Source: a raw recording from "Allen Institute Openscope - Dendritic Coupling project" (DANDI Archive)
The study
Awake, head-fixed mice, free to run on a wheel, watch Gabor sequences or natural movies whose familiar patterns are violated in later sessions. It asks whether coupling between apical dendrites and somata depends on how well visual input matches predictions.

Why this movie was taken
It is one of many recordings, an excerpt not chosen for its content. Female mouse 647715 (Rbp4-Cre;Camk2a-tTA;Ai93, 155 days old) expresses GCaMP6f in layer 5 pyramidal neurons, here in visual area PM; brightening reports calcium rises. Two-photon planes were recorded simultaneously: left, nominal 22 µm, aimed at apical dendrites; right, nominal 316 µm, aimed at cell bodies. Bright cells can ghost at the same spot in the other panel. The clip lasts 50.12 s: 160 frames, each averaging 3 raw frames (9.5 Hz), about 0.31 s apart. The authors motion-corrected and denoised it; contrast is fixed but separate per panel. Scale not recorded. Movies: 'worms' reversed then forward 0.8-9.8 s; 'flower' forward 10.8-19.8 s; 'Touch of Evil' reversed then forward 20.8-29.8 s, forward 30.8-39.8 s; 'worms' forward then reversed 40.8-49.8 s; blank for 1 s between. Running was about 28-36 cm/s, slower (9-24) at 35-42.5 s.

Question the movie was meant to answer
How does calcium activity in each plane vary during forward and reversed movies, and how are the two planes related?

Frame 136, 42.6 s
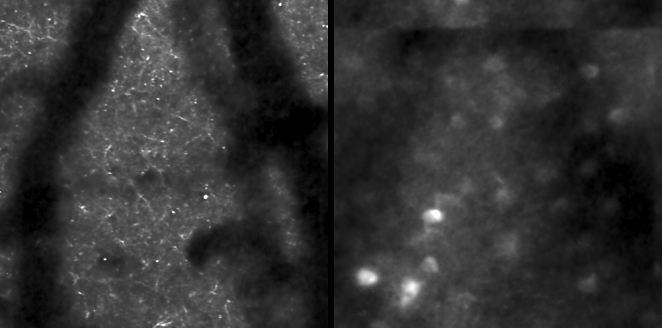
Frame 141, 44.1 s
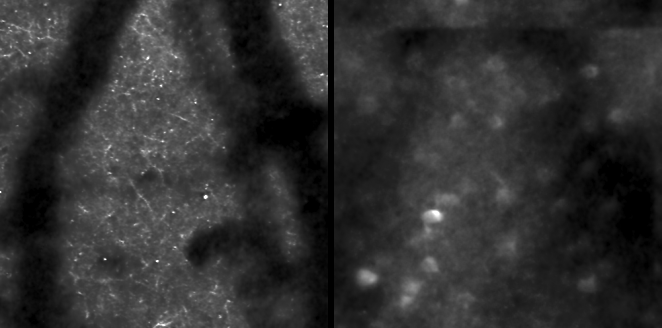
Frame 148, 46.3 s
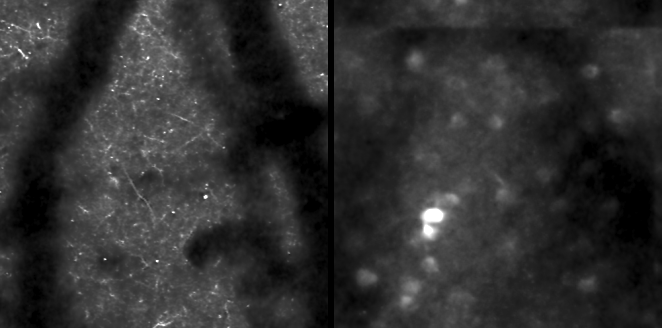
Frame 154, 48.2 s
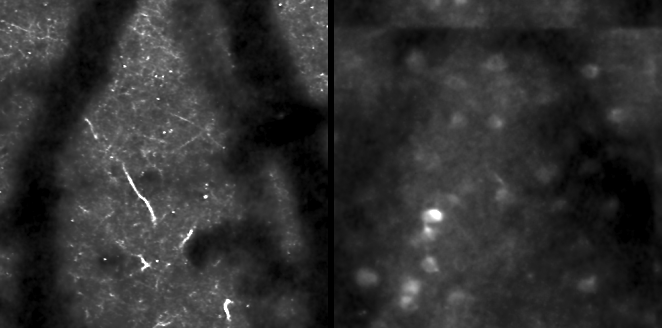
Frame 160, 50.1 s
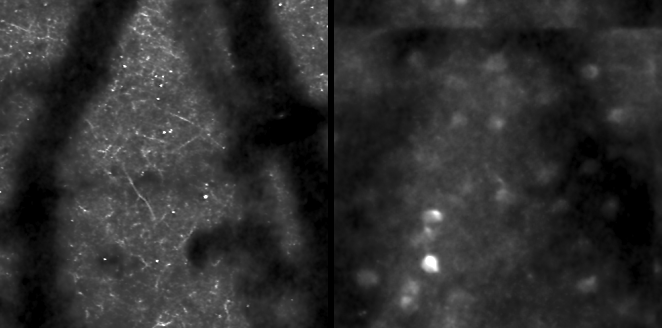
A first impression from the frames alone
Field-wide tuft event that rises, holds and falls as a unit with no somatic burst in view. Frames show the strongest tuft flare of the clip at 48.2-48.9 s. Pieces spread across much of the field brighten together, stay intense for several frames and dim together by 49.2 s, while neighbouring dendrites stay steady. No deep soma rises with the main surge. The plateau is longer than most other tuft flares here. Inference: one tuft with its soma out of plane, sustained by repeated bursts or dendritic (NMDA or calcium) spikes. Tuft-only events are known to be rare in V1, so a hidden soma is the default.

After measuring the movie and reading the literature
A dendrite flare whose cell body was off-camera
Pieces of dendrite near the brain surface lit up together with no cell body lighting up below, but in a next-day recording a cell body that flared with the same pieces, two times out of two, sits at a spot that would have been just outside the first day's picture.

A layer 5 neuron sends its apical dendrite to the brain surface, where it branches into a tuft. An optical slice through a tuft shows scattered fragments. Here five of five named fragments, spread over much of the field, brighten together at 48.2-48.9 s, peak in the same frame and fade together. The rise is 29-66 times the noise. It is the longest flare in the clip, three frames at half height against one or two for the other 39, but many pixels were clipped and the unclipped rim shows a broad peak. A held plateau is not shown, and averaging hides whether spikes repeat.

None of 55 deep blobs follows the flare. Three cells peak one or two frames earlier; two of them also fire without the tuft. The brightest, clipped in the display, is dimming at its rim.

The same mouse's recording a day later offers an explanation. Four of the five pieces flare as a set twice; the top piece clearly joins once. One deep cell body flares with them both times and at no other time. Choosing the best of 58 blobs, only 3 of 150 shifted versions give such a pattern. It is not crosstalk. This cell lies in a band that is the bottom of the image wrapped to the top: such bands match ordinary rows of another day's recording in both tests made. With the 36-row offset between days, the cell would sit about 20 display pixels past the bottom edge of the main clip.

What is seen is the joint flare, its two repeats and the next-day cell. What is inferred is that this cell owns the tuft and was active at 48.2 s; no trunk was traced and it was out of view. The ordinary reading is a tuft-wide event with its soma out of frame sideways, as in V1, where only 1.4% of tuft events lack a somatic one (PMC6974354). The first reader's hidden soma is supported; its sustained-burst or plateau mechanism is untested.

Evidence against should be kept. The top and vessel pieces sometimes flare alone, so a second cell may contribute. At another depth four days earlier, the soma's spot flared twice with no flare at the transferred piece positions, and the branch location flared with only a weak blip at the long piece; the plane differs, so this is inconclusive. The tuft fired at nearly the same moment of the same altered 'worms' trial on both days, but that is one trial per day, noticed afterwards. No paper on this dataset was found.

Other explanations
Tuft-only dendritic (calcium or NMDA) event with a silent soma: about 0.08, not excluded because the soma was out of view. For: 0 of 55 deep blobs follow it. Against: the next-day cell joined the tuft in 2 of 2 events, and in V1 only 1.4% of tuft events lacked a somatic one (PMC6974354).
Several neurons firing together: about 0.12. For: the top piece is nearly absent at next-day frame 78; the vessel piece flares alone at next-day frame 42 (z 12); the top piece blips alone at 35 and 91; at frames 84-85 of rec_15984538 the branch location flares (z 23) with only a weak blip at the long piece (z 7). Against: the four core pieces join in 3 of 3 events. Crossing dendrites could give the lone flares; this is untested.
A visible soma (x78 y288, or the clipped x101 y214): about 0.05. Against: the first fires repeatedly without the tuft, the second is falling.
Processing artefact: under 0.02 for the flare itself. Denoising and 3-frame averaging could smooth onsets and widen the peak, but cannot place five branches that recur next day. The missing soma is in part a framing effect of the imaged field.
Sustained plateau or repeated bursts: cannot tell; needs unaveraged frames. One extra averaged frame and clipping do not separate them, and the same tuft's next-day flares mostly last 2 frames.

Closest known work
Nearest: PMC6974354 (opened in passages). V1 layer 5 tufts show widespread correlated transients (sibling branches r = 0.92); about 40% of somatic events fade before the tuft, and only 1.4% of tuft events lack a somatic one. Same: pieces rise together, with a soma. Differs: V1, sparse labelling and reconstructed cells; here PM, dense labelling, two distant planes, identity inferred. Left as new: nothing biological; only a warning about this dataset's edges and wrapped bands.
PMC11677229 (opened in passages): tracks tuft-wide events in barrel cortex layer 5 across learning, grouping pixels by correlated activity. Differs: area and task.
PMC13537764 (opened in passages): tuft and soma encoding in frontal cortex across sessions; different question.
PMC10192216 and PMC10860604 (opened in passages): earlier OpenScope apical and somatic data, not matched within neurons.
PMC7001879 (abstract seen, not opened): reward-related tuft-wide spikes in barrel cortex.

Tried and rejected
Search of the main clip's deep plane for a soma following the tuft, by trace, rise correlation and onset map: none. The same measurement found a strong match next day, so it can detect one.
Deep cells peaking at frame 152 as source: rejected for the two that fire without the tuft; the third (x123 y297) was quiet otherwise, peaks one frame before the tuft's main rise and was set aside on rise correlation (0.02) and because its next-day position shows no rise in the event maps.
Clipped bright cell hiding a burst: rejected from its rim.
Faint rise in the main clip's wrapped band as the soma's glow: z 4.9, but 5.2 occurs elsewhere, so not used.
Row-continuity test for wrap-around: only suggestive; replaced by band matches.
Looking for the soma and tuft together in rec_15984538: soma spot in view but dim, tuft pieces not securely identified at that depth.
Wider movie locking: not shown. Onset order among pieces: beyond the 0.31 s frame.

